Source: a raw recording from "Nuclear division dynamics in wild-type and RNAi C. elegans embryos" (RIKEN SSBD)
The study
A collection of 3D time-lapse recordings of early C. elegans embryos, either wild type or with one gene silenced by RNAi, made to measure nuclear division dynamics.

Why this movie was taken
It is one of several wild-type (N2) recordings in the collection, with no gene silenced; nobody chose it for what it shows. Imaging is label-free DIC: there is no fluorescent marker, and grey relief reflects differences in optical path, not the amount of any molecule. The six panels are six focal planes of the same embryo, 3.5 µm apart, in reading order, so a nucleus can pass from one panel to the next. Whether the order runs from top to bottom of the embryo is not stated. Scale 0.158 µm per pixel; no scale bar or clock is printed. There are 180 frames, 40 s apart, from 0 to 119.3 min; time since fertilisation is not recorded. Anterior is not marked. No treatment is given during filming. Each frame was shrunk and divided by its median brightness, so overall brightness changes over time cannot be judged. In this copy 21 frames are missing and appear black; they are not events. Material between the planes, and changes faster than 40 s, can be missed.

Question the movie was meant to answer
When and where do nuclei divide in an untreated early embryo, and how do their number, size and position change over time?

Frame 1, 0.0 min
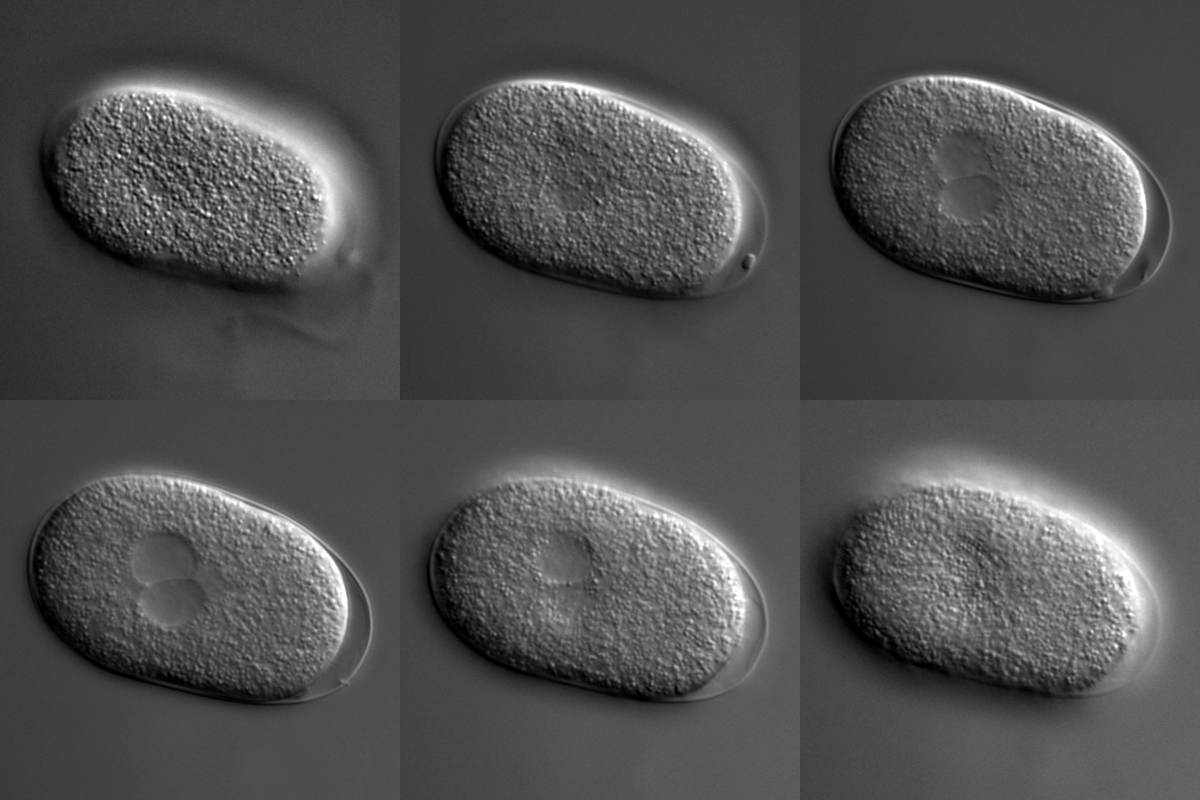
The system is a one-cell *C. elegans* embryo inside its eggshell, and the recording will track when and where its nuclei divide with no gene silenced. Yolk granules and other organelles roughen the cytoplasm in DIC, while nuclei exclude them and look smooth.

From other work, egg and sperm pronuclei meet in the posterior half. Dynein and microtubules from the sperm-derived centrosomes then centre the pair and turn it so that the spindle forms along the long axis. PAR proteins polarise the cortex, making pulling forces stronger posteriorly, so the first division yields a larger anterior AB and a smaller posterior P1, which then divide at different times.

The zygote is now in late prophase or close to it: two large pronuclei lie pressed together with distinct boundaries, so their envelopes are largely intact and the spindle has not formed. The pair sits off centre, and its interface runs roughly along the long axis, suggesting that rotation is well advanced while centring continues. The smooth outline shows no cleavage furrow, and any pseudocleavage has relaxed. A small body in the gap at the end farther from the pronuclei is probably a polar body, making that end the likely anterior; unequal division can test this.

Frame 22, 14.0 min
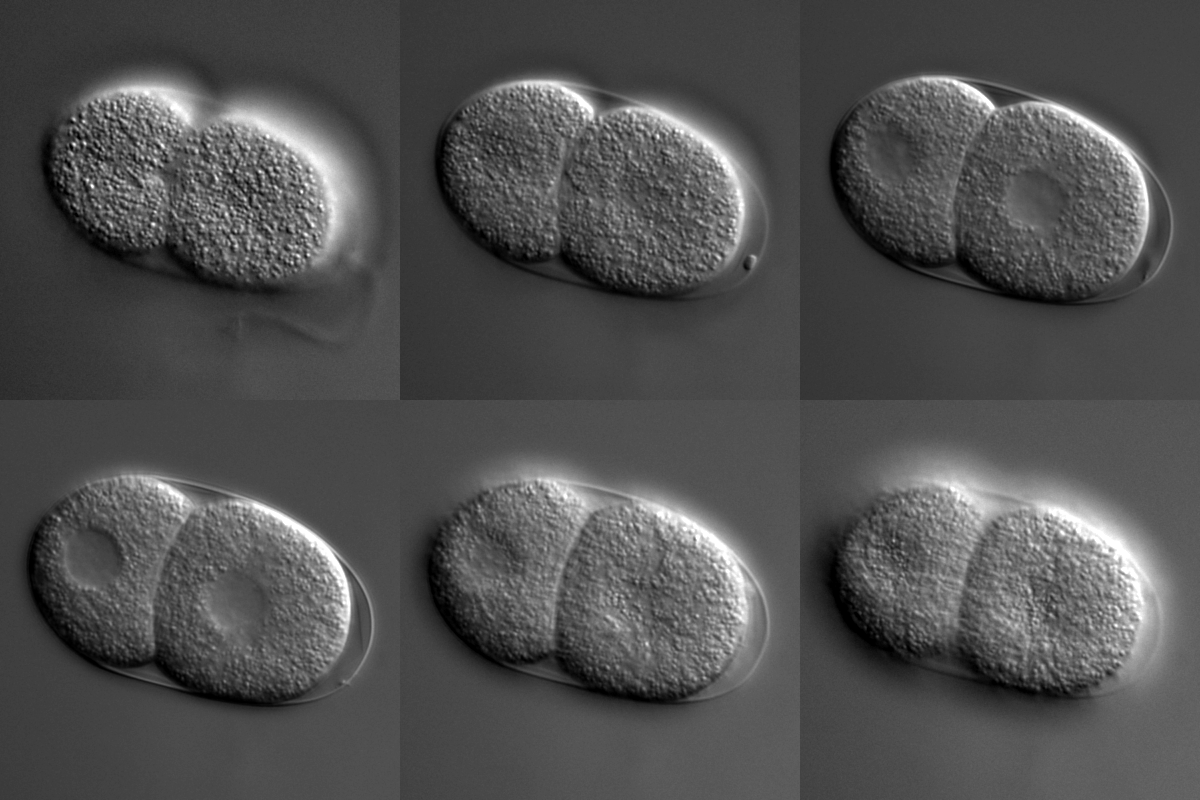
The zygote completed its first mitosis, and both daughters have already rebuilt interphase nuclei. By 2.7 min the pronuclear outlines had gone, leaving a faint smooth area nearer mid-embryo, so envelope breakdown and final centring fell within this gap. By 4.7 min a smooth zone stretched along the long axis, consistent with an anaphase spindle, and the cortex was indenting; a boundary crossed the embryo by 6.7 min. Actomyosin, positioned by the spindle, probably drove that ingression.

The larger daughter lies at the polar-body end, supporting it as AB and anterior, with smaller P1 opposite. This is the outcome expected from stronger posterior pulling.

Nuclei were faint at 9.3 min and large by 12.0 min, as re-formed envelopes import material and swell. AB's nucleus is now central, whereas P1's remains toward the posterior. AB bulges into P1, and both cells have rounded. AB's less even nuclear outline may herald its earlier mitotic entry, but both nuclei remain visible.

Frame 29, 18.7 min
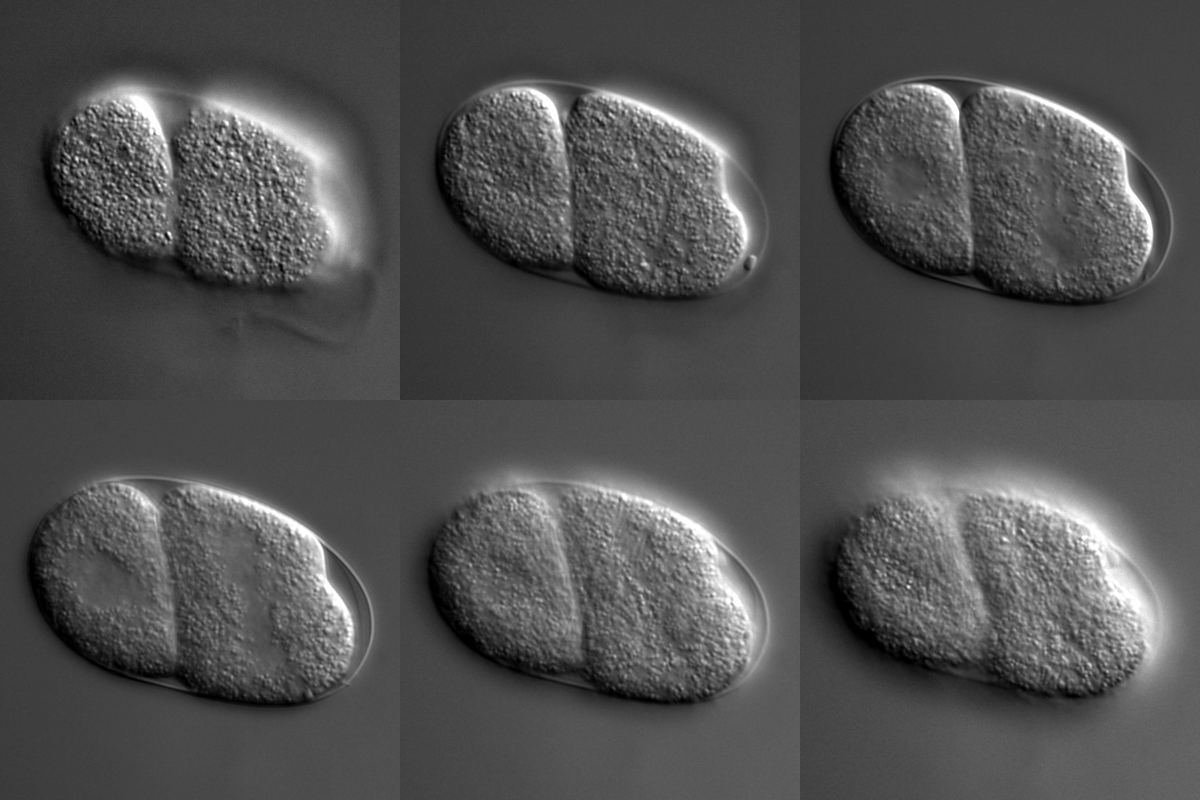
AB has entered mitosis ahead of P1 and is now cleaving, which supports the earlier reading of its uneven nuclear outline. Its nucleus is still recognisable at 16.0 min but is gone by 17.3 min, replaced by a smooth zone lying across the embryo's long axis, so envelope breakdown fell between these times. That zone is probably the spindle region, with granules excluded by microtubules. AB's free anterior surface flattens at 18.0 min and is sharply indented 40 s later. The furrow enters from this side, with no matching notch at the P1 contact. Actomyosin contractility, cued by the anaphase spindle, probably drives it.

P1's nucleus persists to 18.0 min, having shifted toward the cell centre. Its boundary is now blurred, so breakdown may be near or under way. In other work, PAR-dependent enrichment of PLK-1 and CDC-25 in AB, plus checkpoint activity in P1, creates this delay. The AB–P1 interface has also straightened as AB reshapes within the shell.

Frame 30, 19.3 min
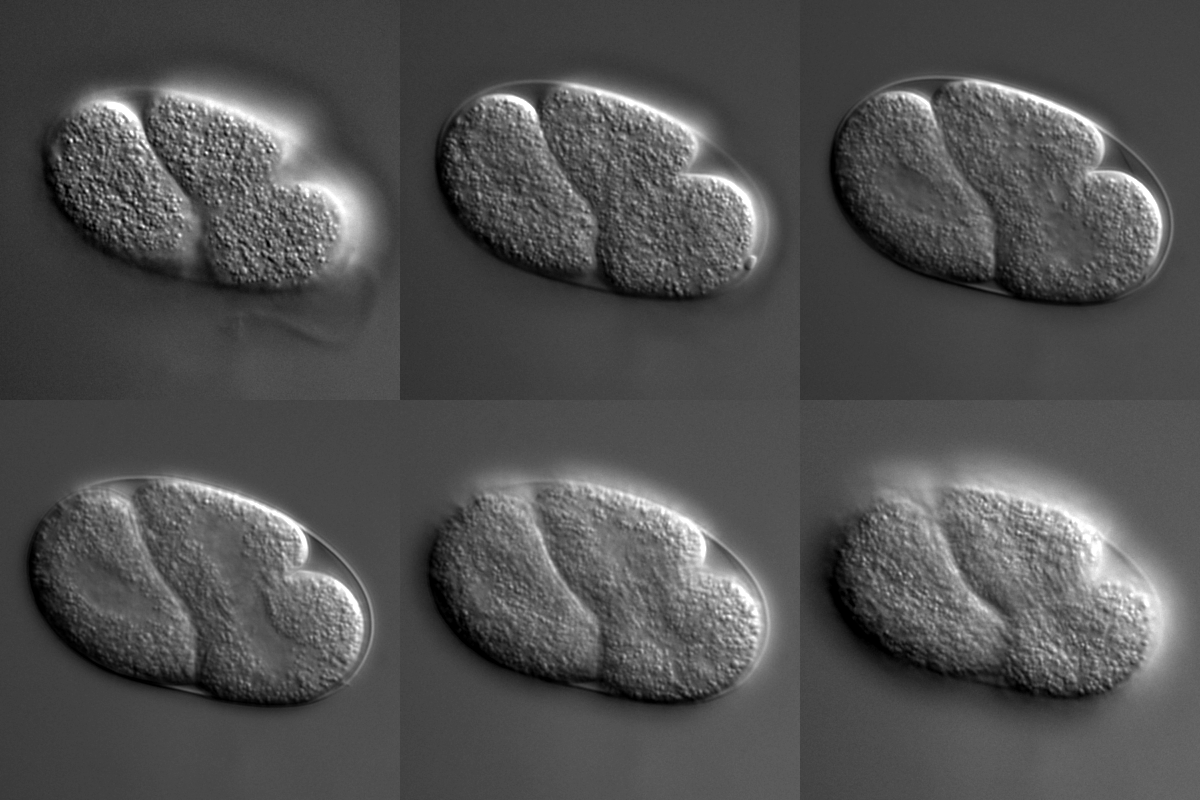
AB is cleaving fast, and as it divides it turns, tipping the whole embryo into a skewed arrangement. In 40 s the anterior furrow deepens from a shallow dent to a cleft between two rounded lobes. One lobe slides posteriorly along P1's flank while the other stays anterior, so the AB–P1 interface, nearly transverse at 18.7 min, now runs obliquely. Two drives are possible: spindle elongation in a shell too narrow for it to lie straight across, or opposite rotation of the two cell halves by the actomyosin cortex. In other work, altering that counter-rotating flow changed the rate of AB's roughly 37° skew while spindle elongation stayed the same, favouring the cortex (PMC7394549); DIC shows only the turn. A bend at the P1 contact now faces the furrow in some planes, but the lobes remain broadly joined, so cytokinesis is incomplete.

In other work, this skew makes the posterior-shifting daughter ABp and the other ABa, with ABp's side becoming dorsal. That assignment is provisional here.

P1's smooth zone has stretched along the tilted interface without a clear nuclear boundary. It has probably entered mitosis, though squeezing by AB could also elongate it.

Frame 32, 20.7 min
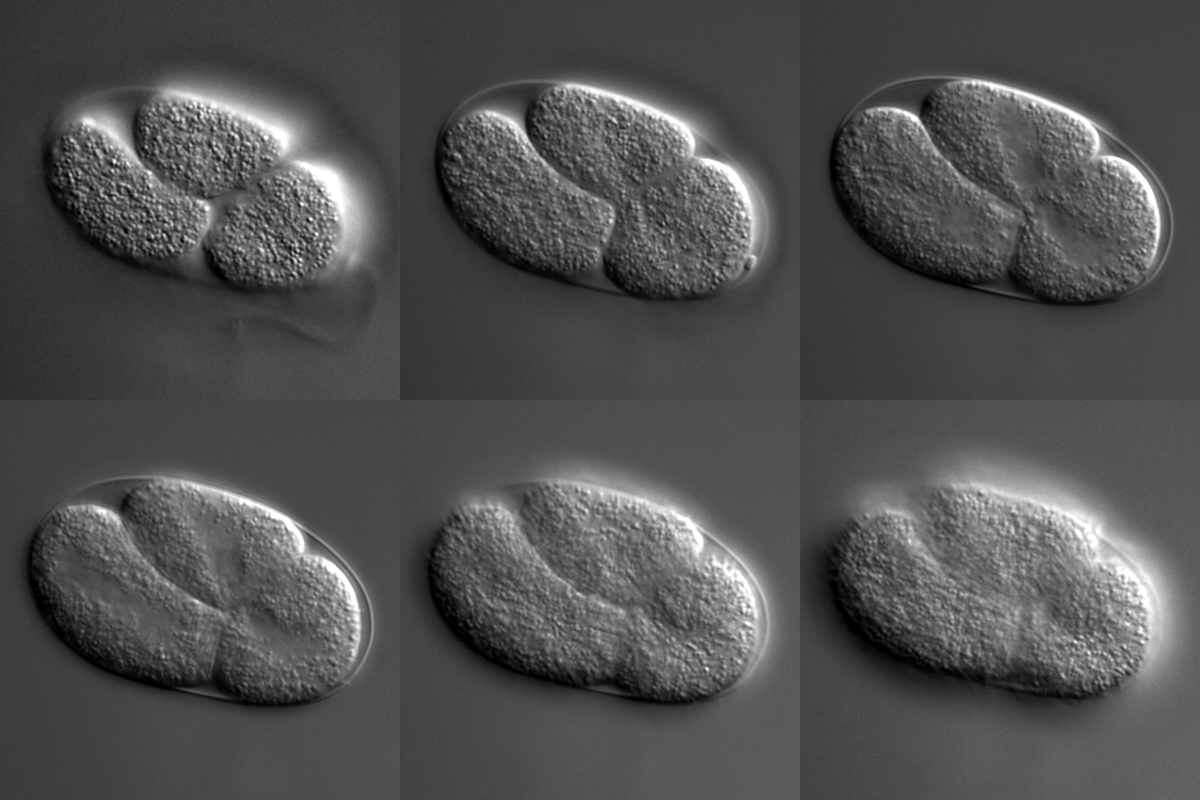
AB's cytokinesis is advancing unevenly around its circumference, with the daughters already parted near one face of the embryo but not clearly separated deeper in. In the outermost plane of that face, a narrow gap runs between the two lobes by 20.0 min and is still there 40 s later. In the middle planes, smooth zones converge on the junction with P1, probably late-spindle microtubules being gathered by the closing ring. The anterior cleft looks shallower there, but this is unlikely to be furrow regression, since separation persists on the near face. The daughters are more likely swelling back against each other as they round up.

The skew continues. The P1–ABp interface tilts further toward the long axis, and P1 reaches under ABp to a short contact with ABa, foreshadowing the four-cell diamond and supporting the ABp assignment. P1's smooth zone now lies along its lengthened axis with no nuclear outline, strengthening the case for mitosis and an aligning spindle. P1 shows no furrow yet.

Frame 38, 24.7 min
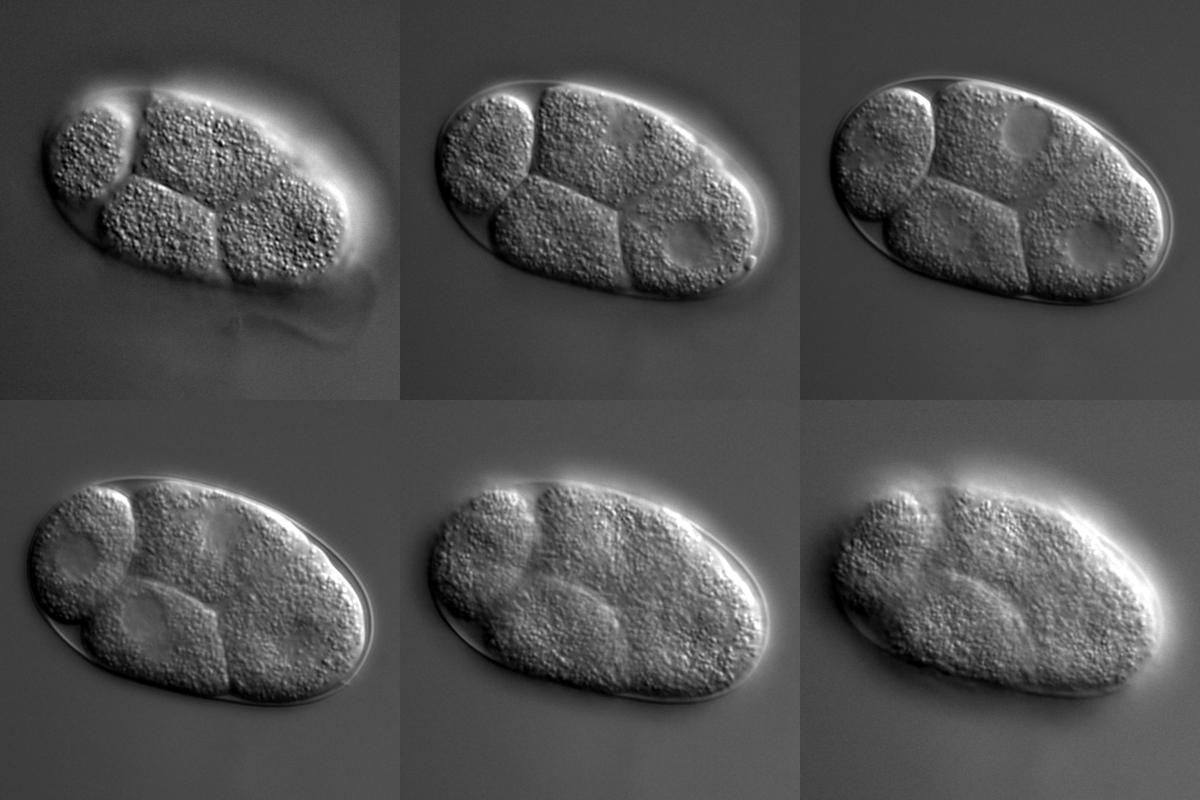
P1 has divided about three minutes after AB, completing the four-cell diamond, and all four daughters have rebuilt nuclei. P1 bends by 21.3 min and is split at 22.0 min in the near planes, confirming that its elongated smooth zone was a spindle. Rounded P2 takes the posterior pole. EMS lies between P2 and ABa, opposite ABp, so ABp and ventral EMS now fit their assigned places.

Nuclei return in birth order. ABa's and ABp's are recognisable by about 23 min, while P2's and EMS's become clear around 24 to 24.7 min, one focal step deeper. Envelope re-formation and import probably drive this swelling.

The ABa–ABp boundary persists as their outer cleft flattens, arguing against furrow regression; adhesion and pressing against the shell probably close it. In other work, P2 contact with ABp permits Notch signalling, while its contact with EMS permits Wnt and Src signalling; DIC shows only the contacts.

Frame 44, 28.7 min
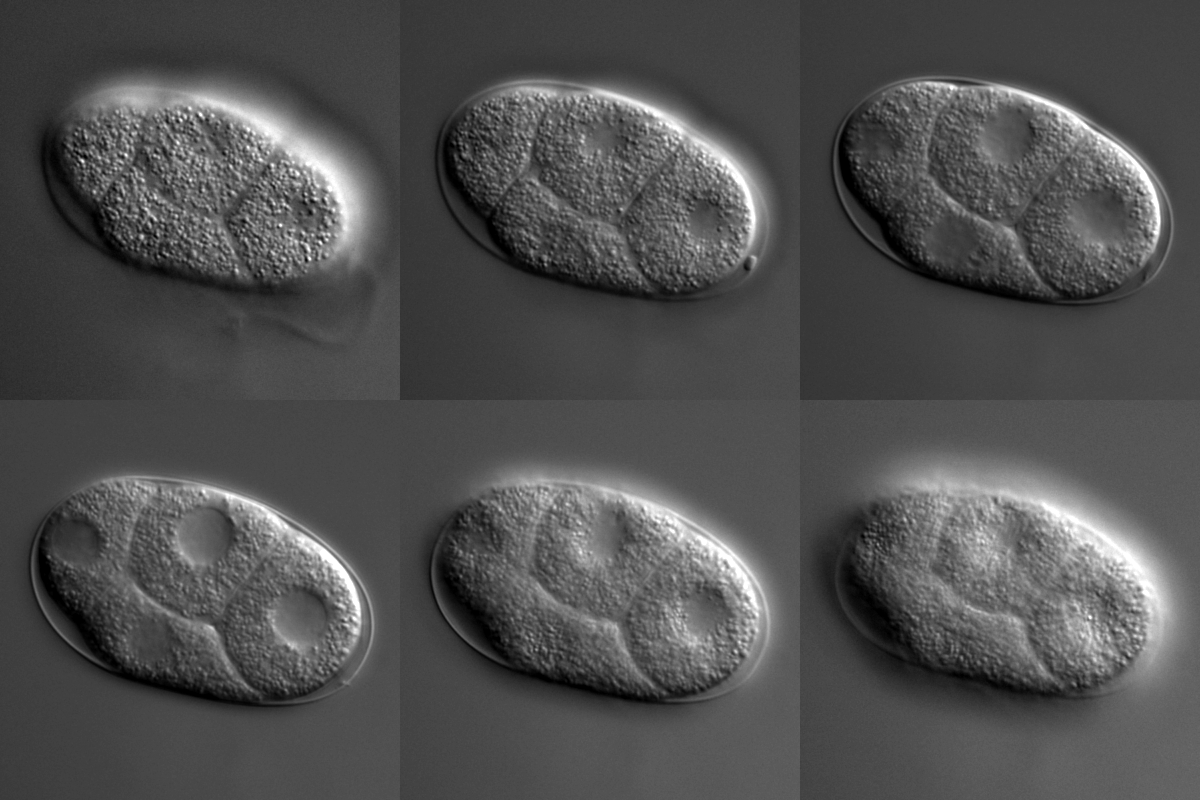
The embryo stays at four cells in interphase, but the balance of shape between its lineages has reversed. At 24.7 min freshly divided P2 bulged into ABp. Their contact was nearly straight by 26.7 min and curved the other way by 28.0 min, with ABp now convex against P2 and EMS. ABa also presses into EMS, while P2 spreads and its clefts with its neighbours close. In shell-free embryos at this stage, surface tension rises in all four cells as the cycle proceeds but most in the AB daughters and EMS, while P2 is at first held apart by high tension at its contacts (PMC12236823). P2 is therefore more likely being out-tensioned by its neighbours than softening on its own; changing adhesion could contribute, and DIC reports neither.

ABa and ABp nuclei have become larger, rounder and sharper, consistent with continued import, and are now clearest a plane or so deeper. EMS's nucleus shifts the other way, so the cells or their nuclei are rearranging in depth. P2's nucleus is smaller, fitting its smaller cell.

The P2–EMS boundary fades in middle planes but persists nearer the first plane, so an oblique contact is likelier than fusion. No nuclear envelope has clearly broken down.

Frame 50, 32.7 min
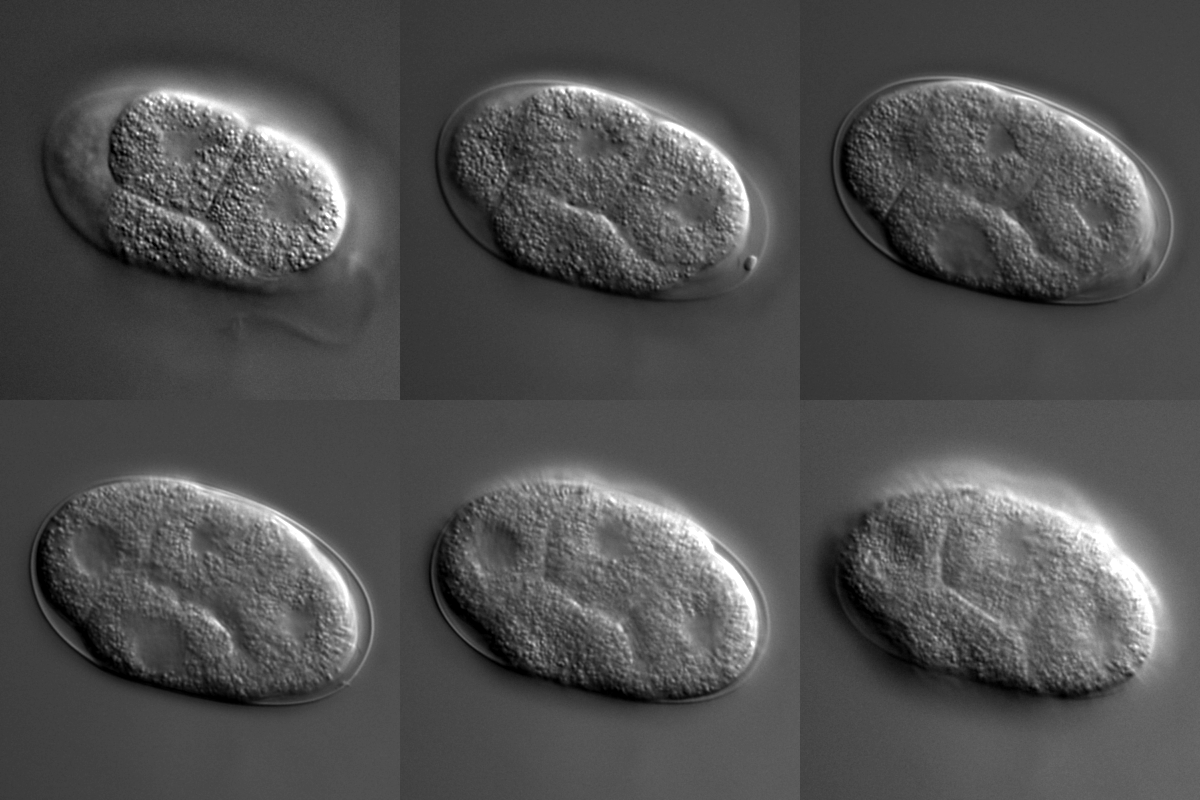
ABa and ABp have entered mitosis nearly together, ahead of EMS and P2, repeating the AB-first order at the next generation. Their round nuclear outlines persist to 30.0 min but are lost by 31.3 min, placing envelope breakdown in that gap. By 32.7 min each has smooth, granule-poor zones recurring from the first plane toward the last. This suggests spindles standing roughly along the depth, or left–right, axis; elongation along that axis would explain why both cells now fill the first plane, from which P2 abruptly withdraws. They are probably in or near anaphase, but a furrow would lie nearly parallel to these planes, so cytokinesis cannot be judged.

EMS and P2 keep visible nuclei. EMS's becomes larger and clearer, while P2's moves a plane deeper. EMS also bulges between the AB daughters, reversing ABp's earlier push there. Mitotic reshaping of the AB cells in the confined shell probably drives these shifts, although EMS tension may contribute.

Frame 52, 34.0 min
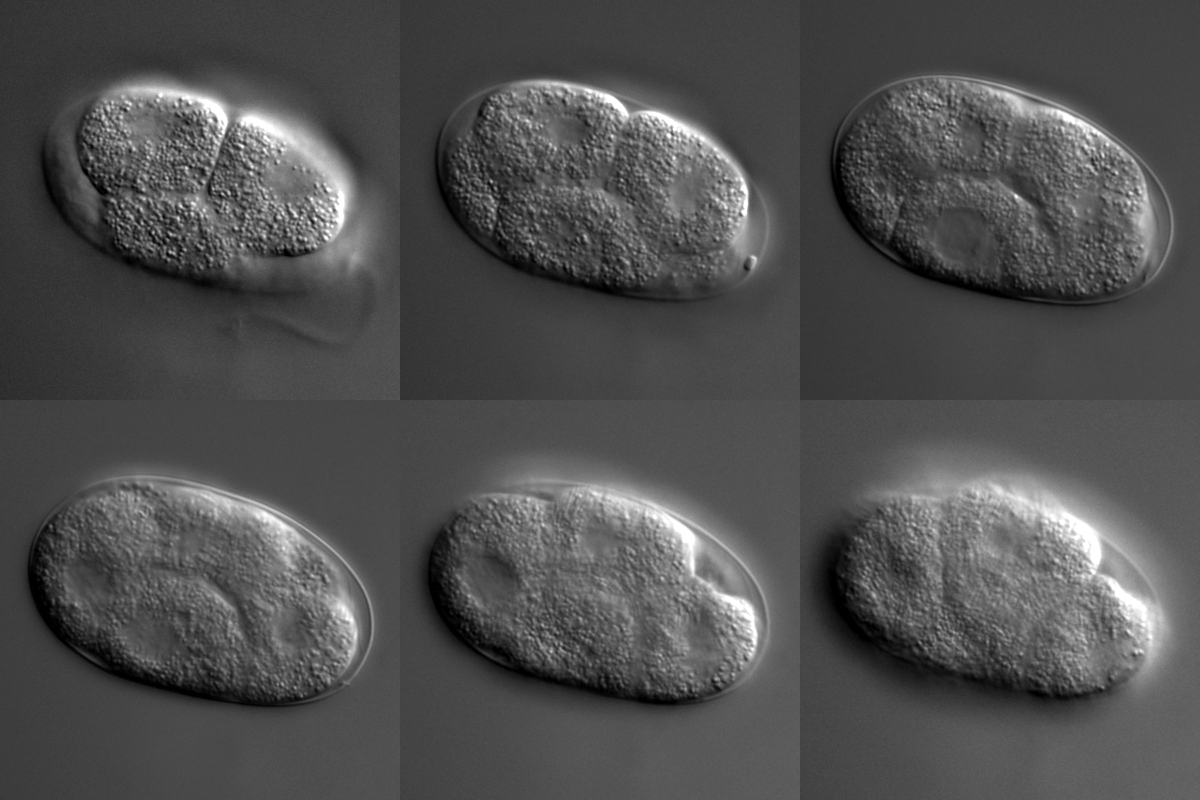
ABa and ABp are skewing as they divide, moving their near and deep halves in opposite directions along the head-tail axis. In the first two planes, ABp's lobe slides posteriorly over P2 and the ABp–ABa cleft deepens and moves back with it. In the last two planes, by 33.3 min, ABp's deep lobe juts anteriorly and a sharp notch separates it from ABa. Each AB cell has a smooth zone both near and deep, with more granular cytoplasm between, supporting the depth-axis spindles and suggesting late anaphase or telophase. The notches lie between ABa and ABp, so they are not cytokinetic furrows, and completion remains unproven.

In other work, chiral actomyosin flows drive this skew, normally placing left AB daughters anterior to right ones. If that holds here, the posterior-shifting near daughters are ABar and ABpr, and the deep pair ABal and ABpl.

EMS keeps a large nucleus and still bulges up between them; P2's nucleus is also still visible. Both therefore lag, as expected.

